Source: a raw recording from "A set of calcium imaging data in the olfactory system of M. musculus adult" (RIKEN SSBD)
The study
In vivo two-photon GCaMP imaging at several stages of the adult mouse olfactory system, comparing activity during nasal airflow and during odors at several dilutions. Many recordings are narrow strips scanned at about 28 Hz so that single sniff cycles can be followed.

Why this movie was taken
It is one trial of a concentration series that also includes acetophenone mixtures, other dilutions and blanks. A living, tracheotomized mouse receives a mixture containing guaiacol, 1:100 (name and dilution inferred from the file label; proportions unknown), under artificial sniffing, one cycle per 0.6 s (inferred). GCaMP3 reports calcium in mitral/tufted cells of the olfactory bulb, probably their dendrites in glomeruli (inferred). Both panels show the same 509 x 24 µm strip, 0.66 µm per pixel, enlarged 3x. Top: fluorescence in gray, lightly smoothed. Bottom: dF/F against the mean of 48-53 s, with 4 µm blur: black no change, red +30%, yellow +80%, white +150% or more, blue -25%, cyan -50%. There are 207 frames, 0.106 s apart, each the mean of 3 scans, covering 48.0-69.8 s of a 73 s recording. Stimulus times were not recorded; odor onset at about 55 s is inferred, and its end is unknown. Motion, bleaching and detector offset are uncorrected.

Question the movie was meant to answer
Does mitral/tufted cell fluorescence change along the strip during this odor trial, and if so where, when, in which direction, and with what relation to the sniff cycle?

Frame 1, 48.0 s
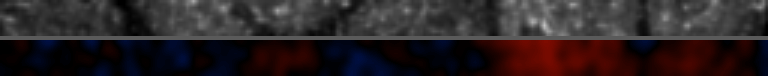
The strip probably crosses several olfactory bulb glomeruli, the neuropil balls where sensory axons sharing one odorant receptor excite the apical dendrites of their own mitral and tufted cells. GCaMP3 in those dendrites reports calcium that enters with depolarization and spiking. Dark gaps divide the finely mottled labelled neuropil into domains roughly 60-100 µm wide, about glomerular size; the gaps are probably vessels or unlabelled periglomerular tissue.

Airflow alone can drive this circuit: in other work, artificial sniffing excites sensory axons in about half of glomeruli, and mechanosensitivity differs with the odorant receptor expressed [PMC13116878]. Odor adds receptor-driven excitation in some glomeruli, while local interneurons can inhibit others. The trial asks how the guaiacol mixture reshapes that pattern.

About 7 s before the inferred odor onset, the bulb is not uniformly quiet. One domain sits about 10% above its own baseline mean, with its edge falling at a dark gap, and the domain beyond the next gap is raised by about 5%. Elsewhere, values scatter slightly above or below the mean. Confinement to domains suggests glomerular units caught at a high point of airflow-driven or spontaneous activity, but a single frame cannot establish sniff phase or exclude tissue motion.

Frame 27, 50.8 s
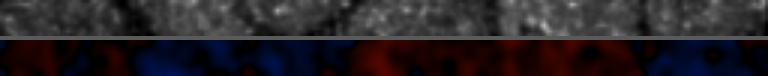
Before the inferred odor onset, the labelled dendrites already wax and wane domain by domain, in a regular rhythm that neighbouring domains share at different phases. The domain just before the one that was raised at 48.0 s peaks five times, at 48.4, 49.0, 49.6, 50.2 and 50.8 s, reaching about 5-13% above its mean. The formerly raised domain follows less than 0.1 s behind it. The two domains on its other side do the opposite, rising together as it falls.

The peaks repeat every 0.6 s, one inferred sniff cycle. That fits airflow-driven mitral/tufted activity with glomerulus-specific phases, perhaps sharpened by interneuron inhibition, although sniff times were not recorded to prove locking. Amplitude varies between cycles, so the drive is not strictly repeated.

The gaps and mottling stay in place and the domains oppose each other, which argues against simple sideways motion; small focal shifts remain possible. Values below the mean are largely troughs of this rhythm rather than active suppression.

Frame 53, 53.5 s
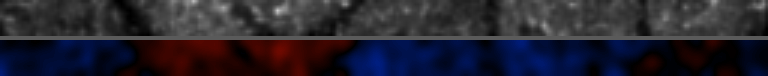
Before the inferred odor onset, the bulb still appears to run on airflow, with glomerulus-sized dendritic domains taking turns being active in every 0.6 s cycle. The domain followed earlier peaks at 51.4, 52.0, 52.6 and 53.2 s, only 4-8% above its mean, and is low once more now. The neighbouring stretch does nearly the opposite, peaking at 51.1, 51.7, 52.3, 52.9 and 53.5 s, with highs of about 6-10% in its outer part. The two are therefore half a cycle out of phase.

The two parts of that stretch rise within about 0.05 s of each other across the dark gap between them, so they may be one glomerulus crossed by a vessel, or two with similar timing. On the far side, the adjacent domain trails the followed one by about 0.07 s. The next domain beats more weakly and about a quarter to a third of a cycle later still, nearly with the two-part stretch, so adjacency does not set the timing.

Such timing probably reflects differing sensory input and local inhibition. The swings stay within their earlier range, giving no sign of an odor response yet and supporting the reading of low values as rhythm troughs.

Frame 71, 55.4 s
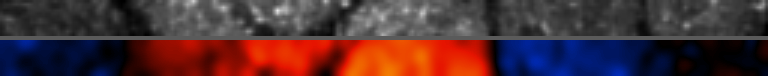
The bulb now shows what is probably its first odor response: receptor-driven excitation in selected glomeruli breaks the airflow rhythm. Until 55.1 s, the followed domain and its far-side neighbour, both still beating every 0.6 s, alternated with the two-part stretch about every 0.3 s.

At 55.4 s the followed domain should be just leaving its trough, yet its dendrites average about 40% above baseline, up from slightly below zero 0.1 s earlier. The adjoining part of the stretch climbs to nearly 30%, about three times its largest earlier high, while the part beyond reaches about 15%, only somewhat above its ordinary peak. That difference weakens the idea that the two parts are one glomerulus.

The far-side neighbour is about 10% low, barely deeper than its usual trough, so there is no clear evidence of added inhibition. The sharp boundary at the gap argues against motion. Sensory axons tuned to the mixture are the likely drive, but a single frame cannot show whether it lasts.

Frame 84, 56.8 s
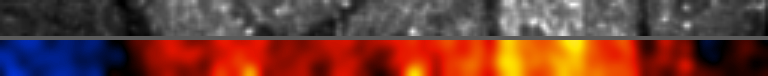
The odor response is a sequence across glomeruli, not a steady plateau. In the followed domain, mitral/tufted dendrites climb to about 130% above baseline at 55.8 s, then fall to roughly 30% by 56.8 s; the same domain reaches only about 30% in this series' blank trial, so most of the burst needs odor. GCaMP-type indicators lose fluorescence at only about 1-5 per second [PMC4630588], so their drive probably ended soon after the peak, through interneuron feedback or receptor adaptation.

The far-side neighbour missed the high expected near 55.7 s, sinking to about 15% below its mean by 56.0 s. That suggests suppression beyond a rhythm trough, through inhibition or reduced sensory drive. It crosses zero at about 56.1 s and reaches about 55% by 56.8 s, dipping once at 56.6 s. Later sensory drive or release from inhibition could explain the delay.

The two-part stretch splits: its outer part peaks near 70% at 55.8 s and 65% at 56.4 s, one sniff apart, just when the inner part dips between its own highs at 55.6, 56.0 and 56.6 s, so they are probably separate glomeruli. The domain beyond the outer part stays about 10% low and loses its sniff pulses.

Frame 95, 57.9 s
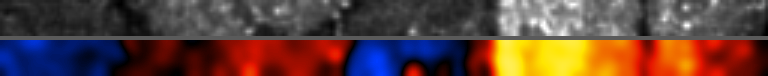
The odor response has handed over between glomeruli: the first responder now drops below its airflow level while later ones keep gaining. In the followed domain, mitral/tufted dendrites fall to about 13% by 57.0 s, cross baseline near 57.4 s and average about 5% below it by 57.9 s, nearly 20% below at the end away from the far-side neighbour. A spot a few micrometres wide inside it is still raised, so individual cells or dendrites shut off at different times. The fall shows no clear sniff rebound and fixed landmarks stay put, so this looks like the start of suppression rather than a rhythm trough. Interneuron inhibition or lost sensory drive could each do this; in other work, suppressed mitral/tufted calcium usually came with reduced glutamate input [PMC8059884].

The far-side neighbour stays high, peaking near 65% at 56.9 s and 80% at 57.5 s, with dips to 40-55% at 57.2 and 57.8 s. The next domain beyond it, just stirring at 56.8 s, reaches about 25% at 57.4 s, so odor is probably recruiting it late.

The outer part peaks at 57.0 and again, more weakly, at 57.6 s, while the inner part peaks at 57.2 and 57.9 s, strengthening the case for separate glomeruli. The domain beyond the outer part remains low.

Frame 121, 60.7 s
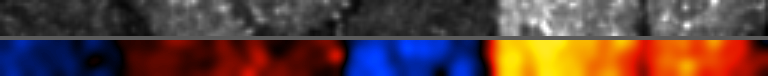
The odor pattern has settled into excited and silenced glomeruli, with sniff timing still running through the excited ones. In the followed domain, mitral/tufted dendrites sink slowly from about 5% to 17% below baseline with no visible sniff pulse. A rhythm trough would have rebounded, so continuing inhibition or lost sensory drive fits better. The domain beyond the outer part also stays about 8% low and pulseless.

The far-side neighbour remains excited but pulses, swinging between about 55-65% and 90-95% every 0.6 s, still on its airflow schedule. The next domain is not yet level: its highs climb steadily, from about 40% at 58.0 s to 70% at 60.4 s. It now peaks just ahead of the neighbour, although under airflow the two were over a quarter cycle apart, so its late recruitment also retimed it.

The outer part's highs fade from about 30% at 58.3 s to 10% at 60.6 s, one per sniff, as if adapting. The inner part holds highs of 20-25%, each about 0.2 s after an outer one. Both shared similar timing under airflow. The inner part has moved about 0.2 s later and the outer slightly earlier, so odor has probably shifted the inner part's input or inhibition.

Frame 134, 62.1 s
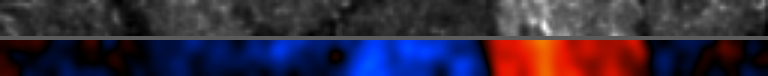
The odor-driven excitation is collapsing, probably because the odor is leaving the nasal airflow. The far-side neighbour and the next domain pulse together once more at full size, reaching about 95% and 75% at 61.0-61.1 s. The neighbour's next pulse, at 61.7 s, reaches under 60%, and it is near 30% by 62.1 s; the next domain falls straight to baseline by 61.9 s without a pulse. The loss therefore falls within about one sniff after 61.1 s and is more than a trough. GCaMP3's slow decay means their drive probably ended earlier; the neighbour's remaining pulse may reflect lingering input.

The inner part peaks again at 60.8 and 61.4 s, continuing its 0.6 s series, but then falls to about 10% below baseline at 62.1 s, when another high was due. Its odor-shifted rhythm therefore seems to be breaking. The outer part also slips below baseline.

The domain beyond the outer part recovers toward baseline, consistent with inhibition lifting. The followed domain stays just under 20% low, so its suppression does not track its neighbours' excitation moment by moment; slow inhibition or adapted sensory axons remain possible.

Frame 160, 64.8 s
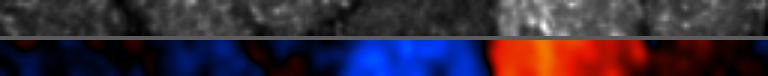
After the steep fall, the bulb settles into an aftermath in which glomeruli regain their sniff rhythm one by one while the first responder stays silenced. The far-side neighbour keeps pulsing every 0.6 s, with mitral/tufted highs of about 30-40% and troughs of 15-25%. Each high now comes roughly 0.1 s later than its airflow schedule predicts, a delay absent during the odor. Slow GCaMP3 decay cannot explain renewed rises; lingering odor or altered excitability could.

The inner part is first silenced itself, flat at 12-16% below baseline from 62.2 to 63.1 s, as if odor withdrawal left it suppressed. Its pulses then return, reaching about 5-10% above baseline at 63.8 and 64.4 s. The outer part stays 5-15% low with weak pulses that rise shortly before the inner part's, so their shared timing is partly back.

The domain beyond the outer part, pulseless during the odor, shows small highs again from 62.2 s. The next domain sits slightly below baseline and begins to pulse faintly at 64.2 s.

The followed domain remains flat near -20%. Because other domains pulse, a general loss of airflow is unlikely; local inhibition or adapted axons remain plausible.

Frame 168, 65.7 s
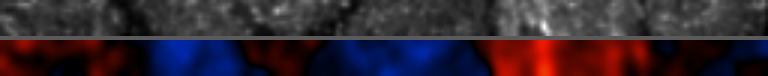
The first responder makes its first sniff pulse since the odor, joining an activity that already shows in the other glomeruli. In the followed domain, mitral/tufted dendrites lift from -20% to -15% at 65.2 s, sink back slightly, then reach about -8% by 65.7 s. The two lifts come about 0.6 s apart and fall on its pre-odor schedule, so its suppression is probably easing enough for airflow input to break through.

The far-side neighbour is at about 32-35% at 64.8 and 65.4 s and about 15-17% at 65.1 and 65.7 s, a full cycle. The next domain follows faintly, a few percent above baseline at its highs.

The inner part peaks at about 5-7% near 65.0 and 65.6 s, roughly a third of a cycle after the neighbour. The domain beyond the outer part reaches about 6% at 65.2 and 65.7 s, with the followed domain's lifts, as the two moved together under airflow.

The outer part stays about 5-15% low, with weak modulation that peaks about 0.1 s before the inner part. Fading inhibition and recovering sensory axons could each explain the followed domain's return.

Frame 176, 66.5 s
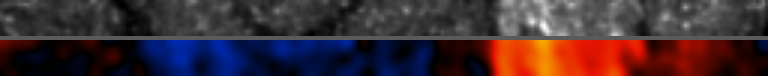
The first responder is escaping its long suppression, and its sniff rhythm grows as it does. In the followed domain, mitral/tufted dendrites lift to about -4% at 65.8 s, sink to about -13% at 66.1 s, then rise quickly to just above baseline at 66.4 s. The highs are 0.6 s apart, and each is higher than the last, so sniff pulses ride on a rising level. Fading inhibition or recovering sensory axons would both do this. The domain beyond the outer part peaks in the same phase, near 6-7%.

The inner part is low at those highs and peaks at about 5% at 66.1 s, much like the alternation under airflow. The outer part, still below baseline, is least low in the same frames, at about -4%, so the two again nearly share timing.

The far-side neighbour pulses strongly, from about 17% to 36% at 66.0 s, back down to 18% at 66.3 s and up to about 38% at 66.5 s. The next domain follows slightly later, with highs that have grown above 10%. Excitability in both therefore seems raised, or some odor lingers.

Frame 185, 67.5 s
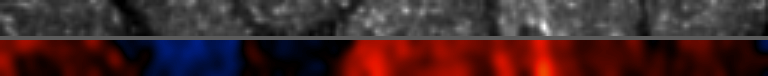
The first responder has regained its airflow rhythm, almost ten seconds after it fell below baseline. In the followed domain, mitral/tufted dendrites sink to about -8% at 66.8 s, reach about 11% above baseline at 67.0 s, dip to about -4% at 67.3 s, then jump to about 18% by 67.5 s. Its sniff highs have climbed with every cycle since 65.8 s. They matched their pre-odor size at 67.0 s and now pass it, so airflow drive is again strong enough to overcome whatever silenced it. Fading inhibition and recovering axons remain indistinguishable.

The outer and inner parts rise together near 66.7 and 67.3 s, in the followed domain's troughs, supporting the return of shared timing and of the half-cycle alternation. The outer part still swings below baseline, so its recovery lags.

Odor's imprint persists in the far-side neighbour. It pulses between about 15% and 38%, peaking near 66.5 and 67.1 s. Before odor it trailed the followed domain by less than 0.1 s; now it peaks almost 0.2 s behind. The followed domain is back on its pre-odor schedule, so the neighbour is the one that moved. The next domain peaks slightly later still.

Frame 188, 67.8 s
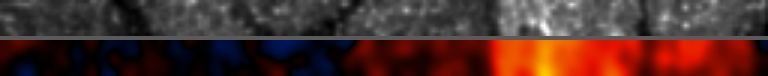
Within one sniff cycle, activity appears in glomeruli in the order of the preceding cycles, so the airflow rhythm is running again but with odor-altered timing. In the followed domain, mitral/tufted dendrites peak near 24% above baseline at 67.6 s, then ease to about 8% by 67.8 s. The far-side neighbour rises as they fall, from about 15% to 40%, with one narrow patch near 60%. The next domain starts last, staying near 5% until 67.6 s and reaching about 22% by 67.8 s, a stronger pulse than its recent ones.

This order is probably set by each glomerulus's own input timing and inhibition rather than by activity spreading through tissue: the domain beyond the outer part peaks early, with the followed domain, while the adjacent outer part is in its trough. The outer and inner parts then both return to near baseline, continuing their alternation with the followed domain.

The neighbour's high comes about 0.6 s after its last, so raised excitability or lingering odor still boosts its sniff response.

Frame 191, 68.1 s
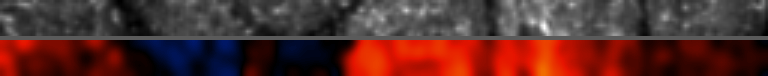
The first responder's rebound now clearly exceeds its airflow activity before odor. In the followed domain, mitral/tufted dendrites fall to near baseline at 67.9 s, then climb to about 30% above it by 68.1 s, more than twice their largest pre-odor high. This peak comes 0.6 s after the last and continues the upward series. Such a quick, domain-wide rise fits a synchronous inhalation-driven input; an overshoot after suppression is likely, although slow baseline drift could add to it.

The domain beyond the outer part rises in step, from baseline to about 13%, also above its usual pre-odor highs. The outer and inner parts peak weakly together at 67.9 s, at about 2% and 6%, then fall, so the outer part has nearly recovered its airflow highs.

The far-side neighbour eases from 40% to about 23% at 68.0 s, its trough, and is only just starting to rise when the followed domain peaks, so it still runs late. The next domain fades to about 8%.

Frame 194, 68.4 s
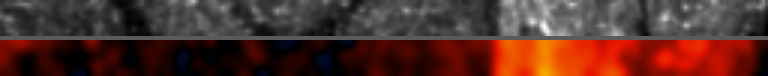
The bulb repeats the same glomerular sequence one 0.6 s sniff later, so its timing is still odor-altered even though airflow drive has recovered. In the followed domain, mitral/tufted dendrites hold near 30% above baseline at 68.2 s, then fall to below 20% and below 10% over the next two frames. Because calcium clearance and GCaMP3 both lag firing, their excitatory burst probably ended near the peak, cut short by the end of inhalation-driven input or by local inhibition.

The far-side neighbour keeps rising through that fall, reaching about 44% at 68.3 s and holding near 40% at 68.4 s. It peaks about 0.2 s after the followed domain, more than twice its lag before odor. The next domain again lags slightly, climbing to about 24% by 68.4 s.

The outer and inner parts sink together to about -5 to -10% at 68.2-68.3 s, then return to just above baseline as the followed domain wanes, sustaining their shared rhythm and alternation with it.

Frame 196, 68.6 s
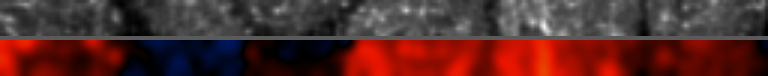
The next sniff starts another round of the same sequence: the early glomeruli fire together while the late ones are still recovering from the last cycle. In the followed domain, mitral/tufted dendrites stay in their trough below 10% at 68.5 s, then jump to about 23% above baseline by 68.6 s across the whole domain. The domain beyond the outer part rises in the same frame, from about 5% to 13%, although the outer part between them starts to fall, to about -4%. Two separated glomeruli switching on within about 0.1 s points to shared inhalation timing in their sensory axons, not to spread through tissue.

The far-side neighbour falls from about 40% to 23%, and the next domain from about 24% to 12%, so both still run late. The neighbour's trough remains well above its pre-odor mean; slow GCaMP3 decay, raised excitability or lingering odor could keep it there. The inner part declines with the outer, slightly less far, consistent with their shared timing.

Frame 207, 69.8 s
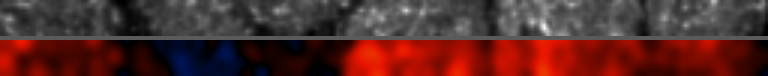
The bulb ends the movie back on a regular airflow rhythm, but with the odor's imprint still on its strength and timing. In the followed domain, mitral/tufted dendrites are high at 68.8 and 69.4 s, one sniff apart, at about 39% and 44%, roughly three times their largest pre-odor high. Their trough-to-peak swing has also about doubled. This makes a rebound likely, through heightened excitability or weakened inhibition; rising troughs mean baseline drift could contribute, but the same domain shows no such growth in the blank trial.

The domain beyond the outer part peaks in step, at about 20%. The outer and inner parts sink together soon after both highs and recover together at 69.1 and 69.7 s, confirming their shared timing.

The far-side neighbour still peaks about 0.2 s late, at 47% and 42% near 69.0 and 69.5 s, then falls to about 20% by 69.8 s; the next domain pulses with it. The odor therefore probably excited, suppressed or retimed individual glomeruli, and not all had returned to their earlier state by the end.

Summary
The strip probably crosses six glomeruli, where sensory axons drive mitral/tufted dendrites and local interneurons can inhibit them. From 48 to 55 s, glomerulus-sized domains beat in every 0.6 s cycle by about 5-10%, some half a cycle apart, probably driven by airflow. At 55.4 s the followed domain, fourth along the strip, broke this rhythm. Its dendrites peaked near 130% above baseline at 55.8 s, crossed baseline near 57.4 s and sank slowly to about -20%, without sniff pulses until 65.2 s. The far-side neighbour dipped as the first responder peaked, then built to about 95%, still pulsing, and the next domain kept growing to 77% at 61.0 s. The inner part shifted about 0.2 s later, the outer part's excitation faded, and the first domain lost its pulses. Excitation shrank within one sniff after 61.1 s, probably as odor cleared, and the inner part fell silent for about a second. From 65.2 s the first responder's pulses regrew on their pre-odor schedule, reaching about 44% by 69.4 s, while the neighbour stayed raised and late. Odor therefore probably changed each glomerulus's strength, sign and timing separately.

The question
Largely yes. Fluorescence changes along the strip, in both directions and within anatomical boundaries. The followed domain rises at 55.4-55.8 s and is below baseline from about 57.4 to 66.4 s. Its far-side neighbour is excited from about 56.2 s and still raised at 69.8 s. The first domain is about 10% low from 55.8 s and recovers near 62 s. Pulsing at 0.6 s runs throughout, except in silenced domains. In the blank, the followed domain and outer part rise only about 25-30% near 56 s, so part of the onset may be valve or residual odor; no lasting suppression or retiming follows there. Attribution to guaiacol is not settled: the acetophenone mixture at 1:100 gives a similar burst, suppression and neighbour excitation, and stimulus and sniff times were not recorded. Sideways drift stays within about 1 µm and the boundaries hold, which argues against motion; small focus changes and baseline drift remain uncorrected, and the detector offset makes all percentages approximate.

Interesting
1. The first responder's brief excitation gives way to about nine seconds below baseline, then a rebound roughly three times its pre-odor highs. The suppression recurs in the three other odor trials checked, but not in the blank. I am confident of the sequence, not the cause. In other work, suppressed mitral/tufted calcium nearly always came with reduced glutamate input [PMC8059884], which favours lost sensory or tufted-cell drive over direct inhibition. Imaging glutamate release alongside the dendrites, with GABA receptors blocked, could separate them.

2. The far-side neighbour sinks about 15% as the first responder peaks, then becomes strongly excited. Lateral inhibition could delay its response, but slower sensory drive or lost airflow input is possible. Confidence is good for the dip and low for inhibition. Optogenetically activating the first glomerulus alone would test it.

3. The neighbour trailed the followed domain by about 0.07 s before odor and by almost 0.2 s at 66.5-69.8 s. The followed domain returned to its old schedule, so the neighbour moved, by about 0.13 s, and only after odor excitation ended. Blank timing stays within a few hundredths of a second. In other work, mitral/tufted glomeruli carry inverted activity long after odor ends [PMC13066794]. Confidence in the shift is good, but it rests mainly on one trial. Repeats at the full 28 Hz, with recorded sniff pressure and odor concentration, would distinguish circuit memory from lingering odor.

